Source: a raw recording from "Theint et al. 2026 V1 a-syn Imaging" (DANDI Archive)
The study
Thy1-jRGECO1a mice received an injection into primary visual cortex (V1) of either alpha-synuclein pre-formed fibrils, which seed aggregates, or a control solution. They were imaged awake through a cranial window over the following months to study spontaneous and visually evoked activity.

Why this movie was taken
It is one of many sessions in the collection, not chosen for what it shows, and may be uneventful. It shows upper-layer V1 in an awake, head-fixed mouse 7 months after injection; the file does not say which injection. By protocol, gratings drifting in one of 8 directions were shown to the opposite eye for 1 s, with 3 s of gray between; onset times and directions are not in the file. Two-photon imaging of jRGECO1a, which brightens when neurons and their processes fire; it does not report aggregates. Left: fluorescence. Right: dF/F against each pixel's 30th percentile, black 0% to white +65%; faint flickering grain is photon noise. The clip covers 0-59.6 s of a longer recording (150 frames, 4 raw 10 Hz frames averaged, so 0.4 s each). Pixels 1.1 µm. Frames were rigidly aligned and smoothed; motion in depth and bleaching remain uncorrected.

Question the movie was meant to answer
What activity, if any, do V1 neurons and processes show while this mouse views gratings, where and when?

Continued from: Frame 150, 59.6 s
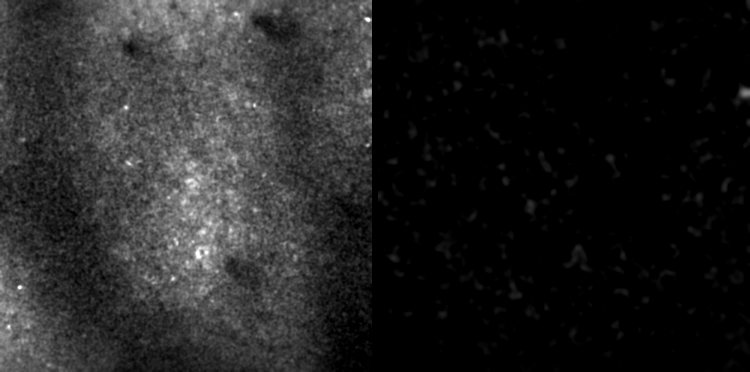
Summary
In upper-layer V1, axons and dendrites form a shared neuropil that carries thalamic and cortical input, while inhibition lets only a few neurons fire strongly. jRGECO1a showed both levels here. Neuropil rose together about every 4 s: peaks near 1.2, 6.0, 10.0, 13.6, 17.2, 22.0, 26.0, 33.6, 38.8, 46.4, 50.4, 54.4 and 58.0 s fit that rhythm with some jitter, and 44.8 s fell outside it. Averaged over cycles, fluorescence swung by about 7%. Deep lulls included 19.2, 32.0-32.8, 45.6 and 56.4-57.2 s.

Compact or ring-like sites, probably somata or thick dendrites, brightened far more, up to or beyond +65%. The cell at the end of the upper chain fired at 5.2-7.2, 28-31, 41.6-42.4, 46.4-46.8 and 49.2-49.6 s, several times with the same side-margin and cluster-side cells. Other sites flared alone, such as a lower-edge site at 20.8-21.2 s and a lower-corner body at 48.0 s. Rapid losses within one frame fit the indicator's 110-180 ms half-decay in these mice (PMC6181368). Fixed, probably lysosomal puncta kept their brightness when neuropil fell and showed no 4 s rhythm, so depth movement is a minor contributor.

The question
Yes, in large part. Sparse, strong transients in roughly soma-sized sites spread over the field sit on brief shared neuropil rises, and both follow a cycle of 4.0-4.05 s, matching the protocol's 1 s grating plus 3 s gray. That is the strongest rhythm in the neuropil. A site beside the central cluster brightens in most cycles and follows it still more tightly. In two other mice viewing gratings, local activity has the same rhythm, and in one of them so does neuropil; in three black-screen recordings, two from this mouse, neither does. The rhythmic signal scales with tissue fluorescence, which argues against stray screen light. Visually driven activity is therefore well supported, as expected from reliable neuropil grating responses in V1 (PMC5519560). Onset times and directions are missing, so latency and tuning cannot be measured, and body movement evoked by the gratings could contribute. Which events are spontaneous is known only loosely. The injection and its effects cannot be inferred.

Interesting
1. One cell beside the lower part of the cluster fires mostly when the others are quiet, at 3.6, 14.4, 20.0, 40.0, 52.0 and 56.0 s. It may respond to grating offset or be released from suppression in the gray period. I am fairly confident of the opposite timing, less of the cause. Stimulus onset times and inhibitory-cell imaging would test it.

2. The group active at 5-7 s returns at 28-31 s and, in part, at 46-47 s, and the active patterns in the first two resemble each other far more than average pairs of cycles do. A shared direction preference is my guess. The direction sequence, with more repeats, would test it. Some bouts last up to 3 s, longer than one grating, so recurrent or state-linked firing may extend them.

3. Not everything follows the gratings: the rise at 44.4-45.2 s comes about a second early, and neuropil sometimes undershoots its usual level, as at 32 and 45.6 s. Arousal or a pause in background firing could explain this; small movements remain possible. Pupil and running records plus a calcium-independent fluorophore would separate them.

